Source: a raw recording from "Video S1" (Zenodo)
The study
The authors film living human U2OS osteosarcoma cells to follow centrosomes, centrioles and the gamma-tubulin meshwork, and compare cells with different gamma-tubulin supply. The comparison line (Video S2) carries an shRNA against gamma-tubulin, an shRNA-resistant TUBG1-GFP and RFP-centrin 2.

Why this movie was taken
It is the TUBG1-depletion condition. The U2OS cells have co-expressed GFP-Cas9, a TUBG1 guide RNA (partial depletion) and RFP-centrin 2 for four days. Grey is RFP-centrin 2, a centriole marker; GFP-Cas9 is not shown, and no channel shows gamma-tubulin, the nucleus or the cell outline. Single panel; no stimulus during filming. 50 frames, one every 150 s, 0 to 122.5 min (the authors say 125 min); no printed clock. Each frame is a maximum-intensity projection of 10 confocal planes 1 µm apart, so movement in depth cannot be seen. Pixel size is unknown, there is no scale bar, and scale may differ from the other videos. The source is a JPEG-compressed presentation video, apparently an enlarged crop, here shrunk, smoothed and given one fixed contrast; fine flickering speckle is probably detector noise.

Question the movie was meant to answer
How do RFP-centrin 2-labelled centrioles behave over about two hours in cells with partial TUBG1 depletion, relative to the comparison line?

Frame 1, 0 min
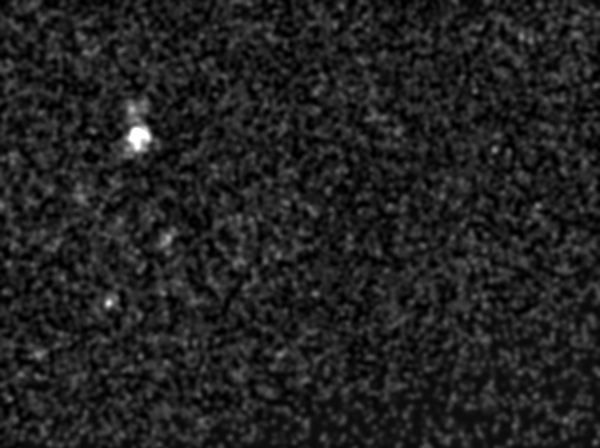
The centrosome of a U2OS cell is a pair of centrioles wrapped in pericentriolar material, where gamma-tubulin complexes nucleate microtubules. In other work, dynein pulling and pushing on those microtubules, together with links to actin and the nuclear envelope, position the interphase centrosome, while a flexible tether holds the mother and daughter centrioles loosely together. This study adds a gamma-tubulin meshwork as a possible further support. Four days of Cas9 and the TUBG1 guide should have lowered the gamma-tubulin supply without abolishing it, so the movie probes whether centrioles still hold together and how far they wander when nucleation and meshwork are probably weakened.

At the start, RFP-centrin 2, which concentrates in the distal lumen of centrioles, is gathered mainly in one compact focus. Its notched outline suggests two closely apposed centrioles that are not resolved, though saturation and projection could hide their number and spacing. A much weaker, possibly double signal lies just beside it, and a few dim foci lie farther off; these could be centrin-containing satellites or aggregates, weakly labelled centrioles, or noise. Centrin is therefore still focused at one main site after depletion, but a single frame cannot show whether that site is stable, and neither cell-cycle stage nor distance to the nucleus can be read.

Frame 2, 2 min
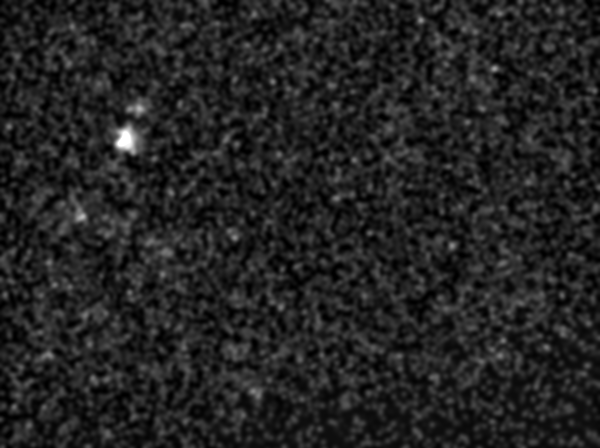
The main centrin focus shifts sideways by roughly half its own width in one 2.5-min interval, while the weak signal beside it stays nearly in place. This difference argues against simple stage drift or the whole cell sliding, and suggests that the centriole-containing site moves within the cytoplasm, independently of its faint neighbour. Unbalanced pulling and pushing on its remaining microtubules, or actin-driven flow, could probably do this, but one step cannot separate directed transport from jiggling, or show that depletion caused it.

The focus also changes from a notched to a more triangular outline yet remains a single compact body. Two tethered centrioles turning relative to each other would fit, although they are still unresolved and tilting in depth would look similar. Of the distant dim foci, the sharpest is no longer detectable and the others cannot be matched securely, which makes stable, separate centrioles less likely there than noise or mobile centrin-containing particles.

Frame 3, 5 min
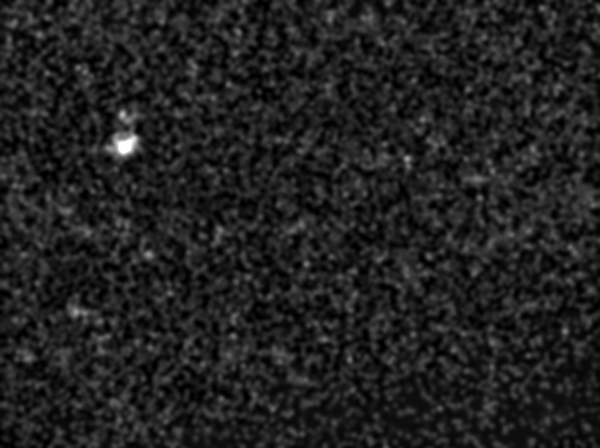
The faint neighbour now moves more than the main centrin focus. The focus stays in one piece and takes a smaller step, about a quarter of its width, away from the neighbour, while the neighbour shifts mostly sideways by about 65% of that width. It goes the way the focus went in the previous interval, so their spacing falls by about 15–20% and the line joining them swings back by nearly 20 degrees. A slack or elastic link through which the neighbour follows late would fit, perhaps holding centrin-rich satellites or a weakly labelled centriole near a centriole-containing site; two unlinked bodies jiggling would too. A shift of the whole cell or stage alone cannot give such unequal steps. The change of direction fits fluctuating forces better than steady transport, though two steps cannot settle it.

The focus is now broader and cup-shaped, with a dim rim facing the neighbour and a faint side extension. Tethered centrioles reorienting would probably look like this, as would centrin material around them, but no separation is resolved. The distant foci again fail to persist in place, which further weakens the case for stable centrioles there.

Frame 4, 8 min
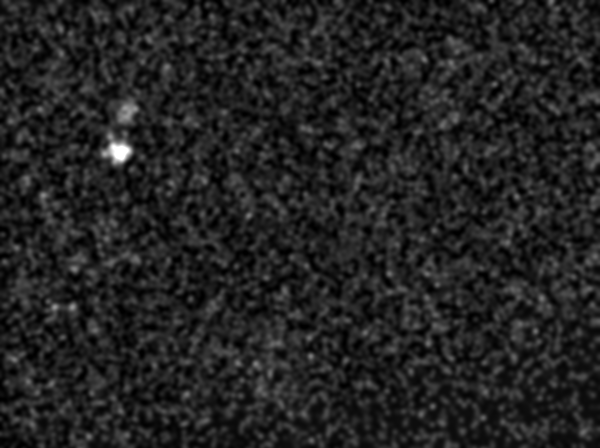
The main centrin focus takes another, larger step of about a third of its width, again away from its faint neighbour, but this time the neighbour does not follow. Their spacing grows by roughly 40%, which rules out shift of the whole cell or stage as the sole cause and argues against a stiff link. A loose or elastic connection remains possible. Uneven microtubule or actin forces on the centriole-containing site could produce this separation.

The neighbour changes from a small bright point with a tail into a broader, even patch. A cluster of centrin-rich material rearranging probably explains this better than a compact centriole, although blurring of a moving or defocused particle could look similar. The main focus loses its dim rim, stays compact and keeps a small side extension, so its centrin is not visibly splitting. Among the distant signals, one area now holds two dim foci close to where one lay at 5 min, so a faint particle may persist there after all.

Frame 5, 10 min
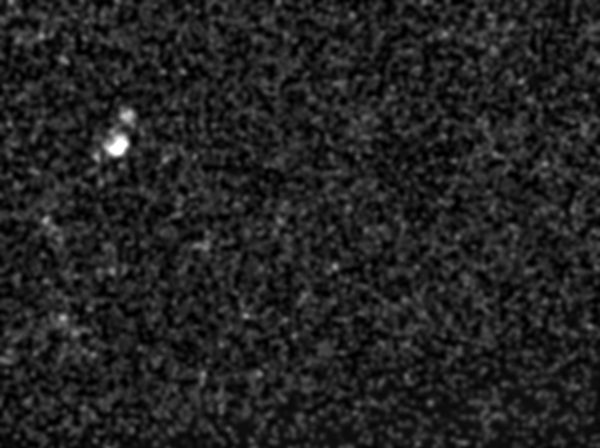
The centrin-marked centriole site reverses, moving back toward its faint neighbour by about a third of its own width, while the neighbour shifts slightly to meet it. Their spacing falls by roughly a quarter, undoing most of the stretch seen at 8 min. The return fits a loose, elastic link or fluctuating microtubule and actin forces better than steady separation, but two unlinked bodies jiggling could do the same, and movement in depth is hidden.

The neighbour is again compact and brighter, so its broad patch at 8 min was more likely transient blur or defocus than the lasting rearrangement of a cluster I favoured. It could still be a satellite or a weakly labelled centriole. The main focus becomes bean-shaped, with a notch toward its neighbour, as two closely held centrioles turning would probably appear, and its centrin remains in one body. A dim spot now sits just off its side, where the small extension was, but could be noise. The distant foci still cannot be matched securely.

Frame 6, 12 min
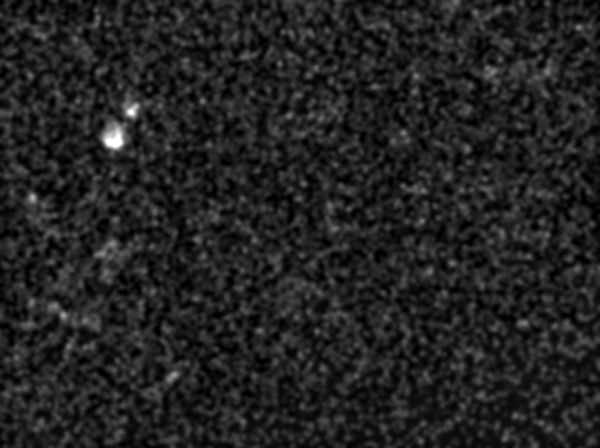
The centriole-containing site and its faint neighbour travel in broadly the same direction, the main focus by about a third to half of its width and the neighbour slightly less. Their spacing hardly changes, while the line joining them swings by roughly 15 degrees. A loose link carried and turned by microtubule or actin forces would fit. So would the surrounding cytoplasm or cell shifting while the two bodies jiggle. A faint distant spot lies almost where one lay at 10 min, which argues weakly against stage drift if it is the same particle.

The main centrin focus is now graded, with its brightest part away from the neighbour and a dimmer cap facing it. Two unresolved centrioles of unequal brightness or depth probably explain this, although motion blur remains possible; no gap opens between them. The neighbour is brighter at its core and forked. The dim side spot seen at 10 min is gone, so it was probably noise rather than a shed centrin particle.

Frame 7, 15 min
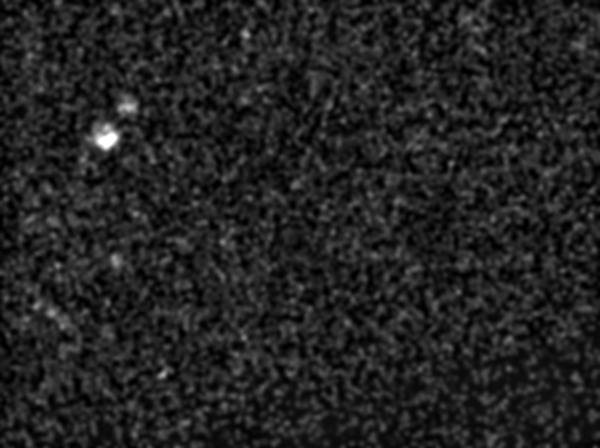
The centriole-containing site moves again, by about a third of its width, and its faint neighbour follows by roughly half to two-thirds as much. Their spacing grows by about 15–20%, while the line joining them barely turns. Part of this step may be shared motion: a distant spot and a dim cluster shift the same way by similar amounts, if they are the same particles. This weakens the 12-min argument against drift, although drift alone cannot change the spacing. Uneven microtubule or actin forces acting across a loose link could, as could two unlinked bodies jiggling.

The neighbour again becomes broad and dim as the spacing grows, as it did at 8 min. It may be moving out of focus or turning, so a lasting loss of centrin is unlikely. In the main focus, the bright centrin core now carries a small, dim bump facing the neighbour. This probably marks a second, weaker centriole or nearby satellite material, but it stays joined, so centriole splitting is not shown.

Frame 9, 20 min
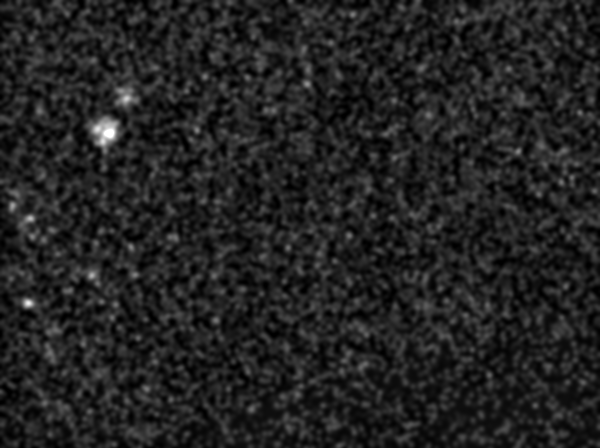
The centrin-marked site now shows internal structure while staying together. A side arm first extends from its bright core. By 20 min a second, weaker peak stands about half the site's width from the core, slightly closer than the arm's tip was, within shared dim signal. Two loosely tethered centrioles turning into view would probably look like this, although a centriole with satellite material would too. The peaks do not move steadily apart, so lost cohesion is not shown. The smaller saturated core could reflect redistributed centrin, defocus or bleaching.

The site and its faint neighbour barely shift at first, then move together by about a quarter to a third of the site's width, with little change in spacing. A distant spot moves the opposite way, if it is the same particle, so stage drift alone is unlikely. A loose link or shared cytoskeletal flow remains plausible. Another distant focus is newly sharp, perhaps a centrin-rich particle condensing or entering focus.

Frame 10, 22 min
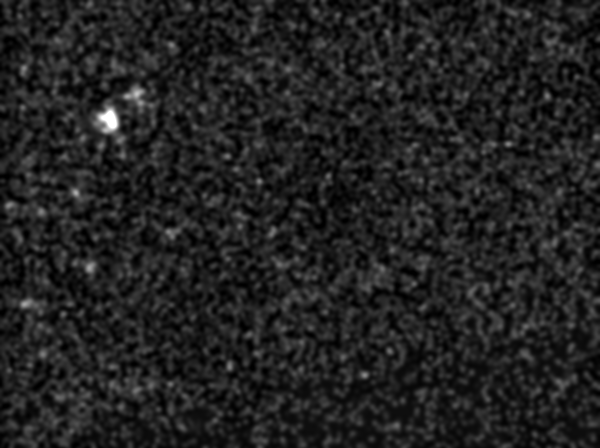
The centriole-containing site stays together and regains a single compact shape. The weaker peak seen at 20 min is no longer separate; it has merged into a wedge-shaped bright core, with a dimmer skirt on the side away from the faint neighbour. Two tethered centrioles turning to overlap in projection would probably look like this, so the earlier peaks did not mark the start of splitting. Because the saturated core has grown again, bleaching, which I listed at 20 min, is unlikely to have shrunk it; tilt, defocus or motion blur fits better.

The site takes one of its largest steps so far, more than half its width, while its neighbour moves by roughly 40–45% of that width in a different direction. Their spacing is still almost unchanged and the line joining them swings by nearly 20 degrees. A loose link turned by microtubule or actin forces would fit, though chance remains possible. The sharp distant focus persists almost in place but dims, which argues against stage drift and against lasting centrin condensation there.

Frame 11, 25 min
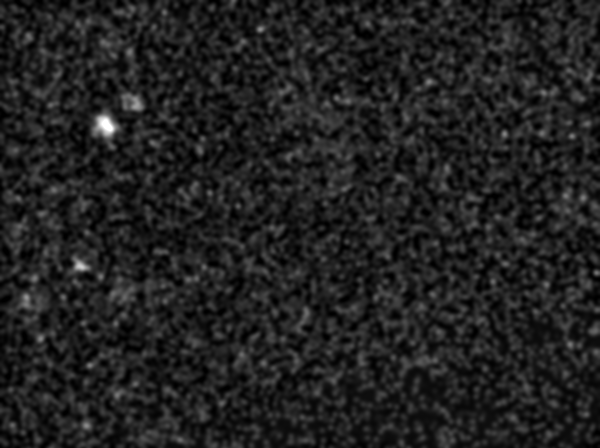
The centriole-containing site and its faint neighbour move again in broadly the same direction, the main focus by about a quarter of its width and the neighbour slightly more. Their spacing shortens only slightly and the line joining them barely turns. A loose link, or cytoplasm carrying both, would fit. Stage drift alone is unlikely, because one distant focus stays nearly in place while another brightens and lies off in a different direction, if these are the same particles.

The main centrin focus holds together. Its core narrows into an oblong, with the dimmer skirt still on the side away from the neighbour, as two unresolved, tethered centrioles tilting would probably appear; no gap opens.

The neighbour spreads into a dim patch with a darker middle. A loose cluster of centrin-rich particles, or defocus with noise, is likelier than a centriole seen end-on, since centrin fills the narrow lumen. This broadening comes without stretching, so its pairing with wider spacing at 8 and 15 min was probably coincidental.

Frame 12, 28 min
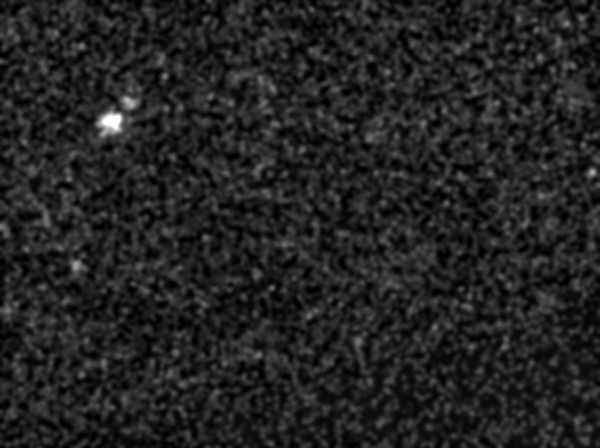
The centriole-containing site moves toward its faint neighbour by about a third of its width, while the neighbour shifts slightly back to meet it. Their spacing falls by about a quarter and the line joining them swings by roughly 10 degrees. The neighbour and a persistent distant focus make similar small shifts in the same direction, so slight drift may carry both, but the main site moves against it. Unbalanced microtubule or actin forces on the centrioles probably explain this better than drift. An elastic link recoiling is possible, but no stretch came just before.

The main centrin focus holds together while its saturated core broadens from an oblong into an angular body with short arms. Two tethered centrioles turning, or more of their centrin coming into focus, would fit; no gap opens.

The neighbour is compact and brighter-cored again, so its hollow patch at 25 min was more likely defocus with noise than a loose cluster.

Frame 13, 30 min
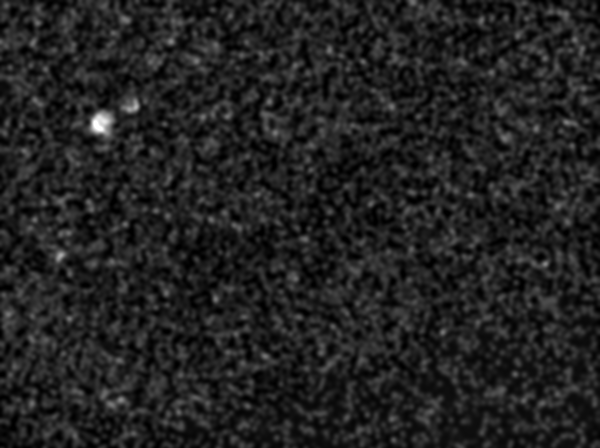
The centriole-containing site reverses its last step, moving away from its faint neighbour by roughly half of its width, while the neighbour shifts only slightly the other way. Their spacing grows by about 30%, back to roughly its 25-min value, and the line joining them swings by nearly 20 degrees. Stage drift alone cannot do this. A distant focus moves in broadly the same direction as the main site but farther, if it is the same particle, so local cytoplasmic flow may contribute alongside microtubule pulling or pushing. The back-and-forth fits a site fluctuating within a limited range, with or without a loose link.

The main centrin focus is now rounded, with a saturated band away from the neighbour and a dimmer lobe facing it, divided by a thin crease. Two tethered centrioles lying side by side would probably look like this, though noise could carve such a line. The lobes stay joined, so cohesion persists. The neighbour dims to a curved rim, as likely defocus as rearrangement.

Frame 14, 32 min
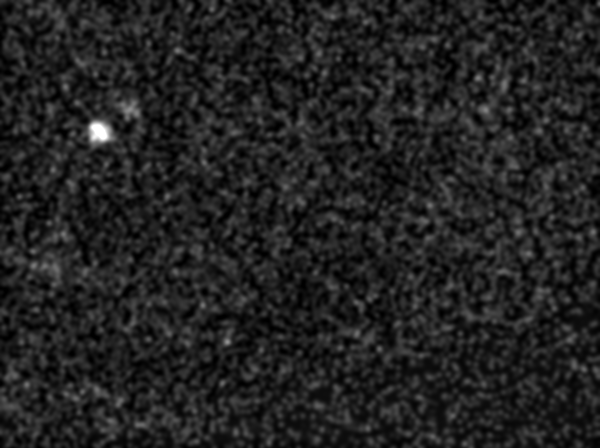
The centriole-containing site moves again, by about 40% of its width, partly away from its faint neighbour and partly across the line joining them. The neighbour follows in broadly the same direction but less than half as far, so their spacing grows by about 10–15% and the line swings by only 5–8 degrees. Shared drift or flow may carry both, but the site's extra movement probably needs local microtubule or actin forces. A loose link is neither required nor excluded.

The main centrin focus stays in one body. The crease seen at 30 min is gone, so it is weak evidence for two side-by-side centrioles. A saturated oblong core now lies nearer the neighbour, with a dimmer, notched skirt on the far side, reversing the earlier arrangement. Tethered centrioles turning or changing depth would fit, but this projection cannot tell which.

The neighbour becomes broad and dim again, probably through defocus. The sharp distant focus is gone, leaving only a diffuse patch nearby that cannot be matched securely.

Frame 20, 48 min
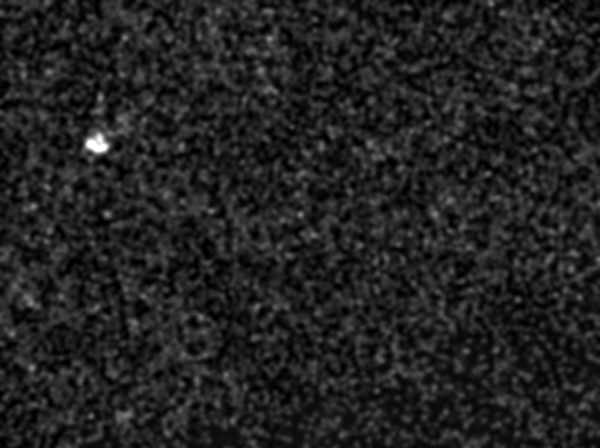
The centriole-containing site wanders without breaking apart. Its small steps, mostly a quarter of its width or less, largely cancel until about 42 min, then carry it roughly half a width from its 32-min position. The faint neighbour first draws closer, cutting their spacing by about 30% by 38 min, then fluctuates without restoring the full gap. Both end displaced the same way, so a loose link or shared cytoplasmic or cell movement fits better than progressive separation.

The diffuse distant patch, which I could not match at 32 min, may be a real centrin-containing particle: a focus nearby recurs and shifts mostly one way, by nearly two site widths. Its greater travel rules out uniform drift; transport, flow or cell rotation could carry it.

The main centrin signal now forms a curved bright band with a side arm and thin cleft. Tethered centrioles turning, perhaps with satellite material, would fit, but the lobes remain joined and do not count centrioles. The dim spots beyond the arm are probably noise.

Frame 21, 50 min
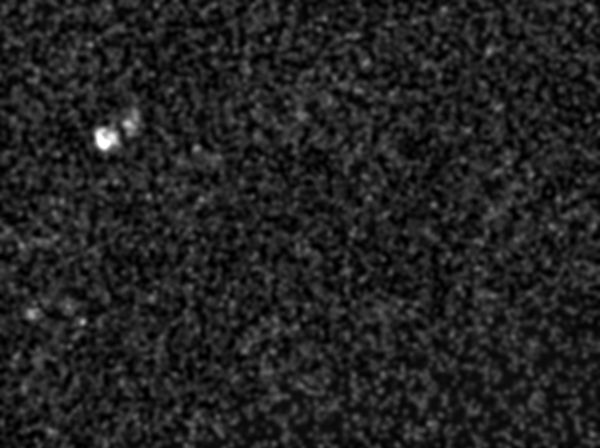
The centriole-containing site makes one of its larger recent steps, moving by roughly 40–45% of its width, partly toward its faint neighbour. The neighbour shifts in broadly the same direction, but less far. Their spacing falls by about 15% and the line joining them swings by only 5–10 degrees, though the neighbour's diffuse outline at 48 min makes these values approximate. Cytoplasmic or whole-cell movement may carry both, with uneven microtubule or actin forces adding to the site's motion; a loose link is also possible.

The neighbour regains a bright core with a curved extension. This recovery again favours changing depth or orientation over lasting centrin loss, and its shape could reflect a small satellite cluster.

The main centrin focus stays in one body. Its side arm and cleft give way to a bright crescent away from the neighbour and a dimmer, attached lobe facing it. Tethered centrioles turning would probably look like this, but their number remains unresolved. The dim spots beyond the former arm are gone, consistent with noise.

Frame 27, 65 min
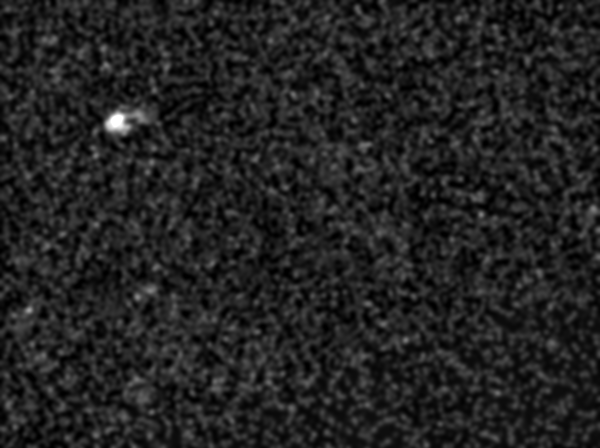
The centriole-containing site stays in one body but moves unevenly: it makes small steps until about 60 min, then travels about a third of its width in one interval and continues more slowly the same way. Its net travel is close to one site width, and most comes in the last 5 min. A brief imbalance of microtubule or actin forces could do this, but so could a shift of the whole cell.

The faint neighbour travels broadly the same way but less far. Their spacing fluctuates and ends roughly 20–25% shorter, while the line joining them swings by about 15 degrees, so shared movement is not the whole explanation.

By 65 min dim centrin signal bridges the two, as it did at 55 and 62 min but hardly at 60 min. They probably overlap in projection, though satellite material could lie between them; this does not show a tether. The site's core is again rounded after several lobed forms, with no lasting gap. At 60 and 65 min a faint distant focus lies near where the travelling particle was at 50 min. If it is the same one, its movement has paused, which leaves the earlier transport standing; other distant foci are too brief to track.

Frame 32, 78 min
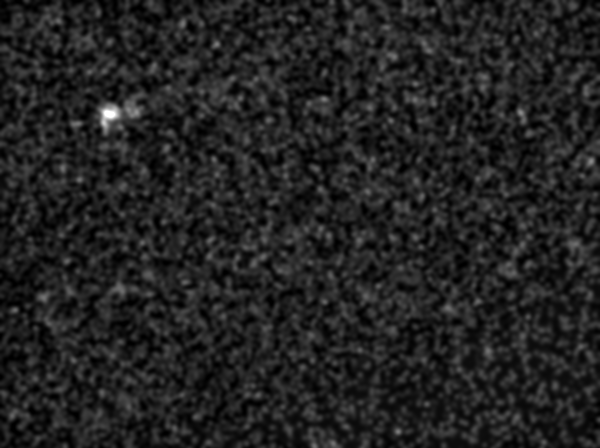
The centriole-containing site stays in one body, and the faster run that ended at 65 min does not continue. It barely moves at first, then takes changing steps of about a fifth to 40% of its width. These partly cancel, leaving it just under half a width from its 65-min position. The faint neighbour ends displaced similarly, with spacing and angle almost unchanged. A loose link or shared cytoplasmic or cell movement fits, with fluctuating microtubule and actin forces probably adding the jitter; lost cohesion is not shown.

The neighbour sharpens at 68 min, nearly disappears at 70 min and returns by 75 min, so movement through depth is likelier than loss of its centrin. Signal between the two comes and goes: it drops low at 70 min, runs without a break at 72 min, and at 78 min dips only to about half the neighbour's brightness. The bridge is therefore neither steady nor gone, as changing overlap in projection would produce.

At 78 min a thin, dim arm extends from the site's smaller bright core. A second centriole tilting into view or satellite material could produce it, but it remains joined and appears in only this one frame.

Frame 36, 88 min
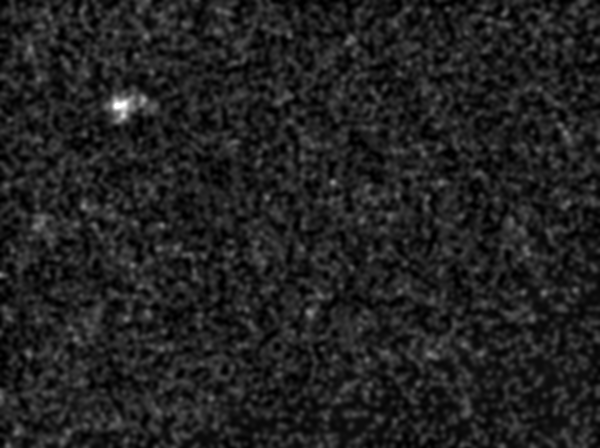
The centriole-containing site stays in one body and moves unevenly, with a net travel of about 60% of its width. It barely moves at first, jumps by roughly 40–45% of its width between 80 and 82 min, then turns and slows. The faint neighbour ends displaced similarly, so their spacing fluctuates without lasting separation. A loose link or shared cytoplasmic or cell movement still fits, with varying microtubule and actin forces probably adding the uneven steps.

The dim arm at 78 min was not just a one-frame event: weak signal stays on that side, and by 88 min a second peak lies about half a site width from the core. A tethered second centriole tilting into view, or attached satellite material, would fit better than noise, but joining signal gives no sign of lost cohesion.

The neighbour now shows two weak spots, perhaps satellites. A distant focus, if matched correctly, moves over one site width between 80 and 82 min, then disappears, too briefly to establish particle transport.

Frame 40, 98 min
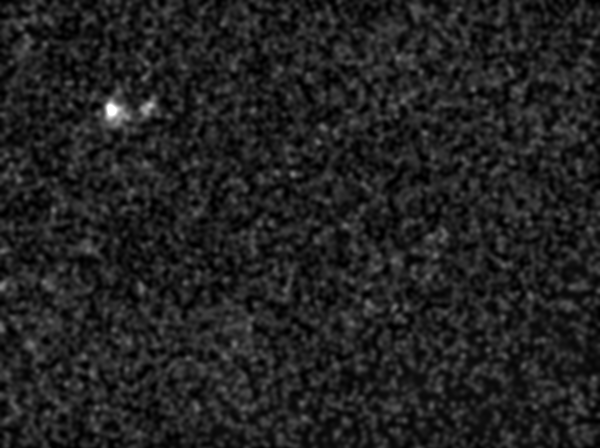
The centriole-containing site stays in one body but pulls away from its faint neighbour. It first jumps about half its width toward the neighbour by 90 min, then turns. Another half-width step between 92 and 95 min and a slower one after it carry it away, for a net travel near 45%. The neighbour ends almost where it was at 92 min, so the site's own movement opens their spacing by roughly half, which whole-cell or stage shift cannot explain. Uneven microtubule or actin forces on the centrioles probably can. A loose link would have to be slack or stretchable; two unlinked bodies would also fit, and one wide frame does not establish lasting separation.

The neighbour almost vanishes at 95 min, then returns brighter as a short bar, again favouring movement through depth over centrin loss. The site's second peak does not persist: it becomes a side lobe, then merges into a compact core with a dim skirt. Tethered centrioles turning into overlap would fit, so centriole splitting is still not shown.

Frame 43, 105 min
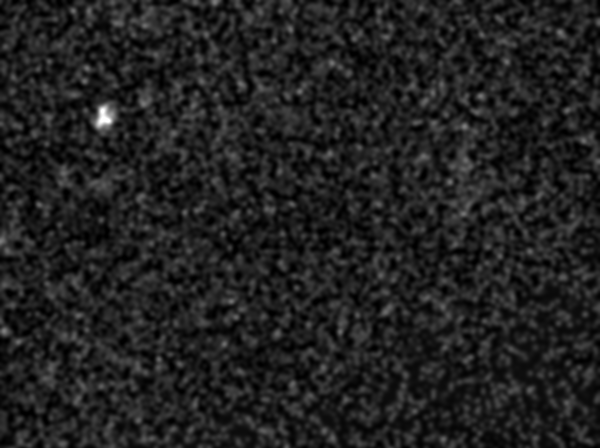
The centriole-containing site keeps creeping in one piece, in slower steps of roughly a fifth of its width. The first two continue the 98-min direction and the last turns aside, for a net travel near 45%. Its spacing from the faint neighbour dips by about 15% at 100 min and recovers by 102 min, so the gap that opened by 98 min was not confined to one frame. Sustained microtubule or actin pulling could explain the site's drift, but movement of the whole cell could contribute.

The neighbour broadens, sharpens and then almost vanishes. If the faint patch left at 105 min is the neighbour, spacing is about 25% wider than at 98 min, but noise makes this insecure. Movement out of focus is likelier than centrin loss, given earlier recoveries.

A second centrin peak reappears about half a site width from the core at 102 min, then gives way to a waisted, two-lobed core by 105 min. Tethered centrioles turning would probably look like this; the lobes stay joined, so lost cohesion is not shown.

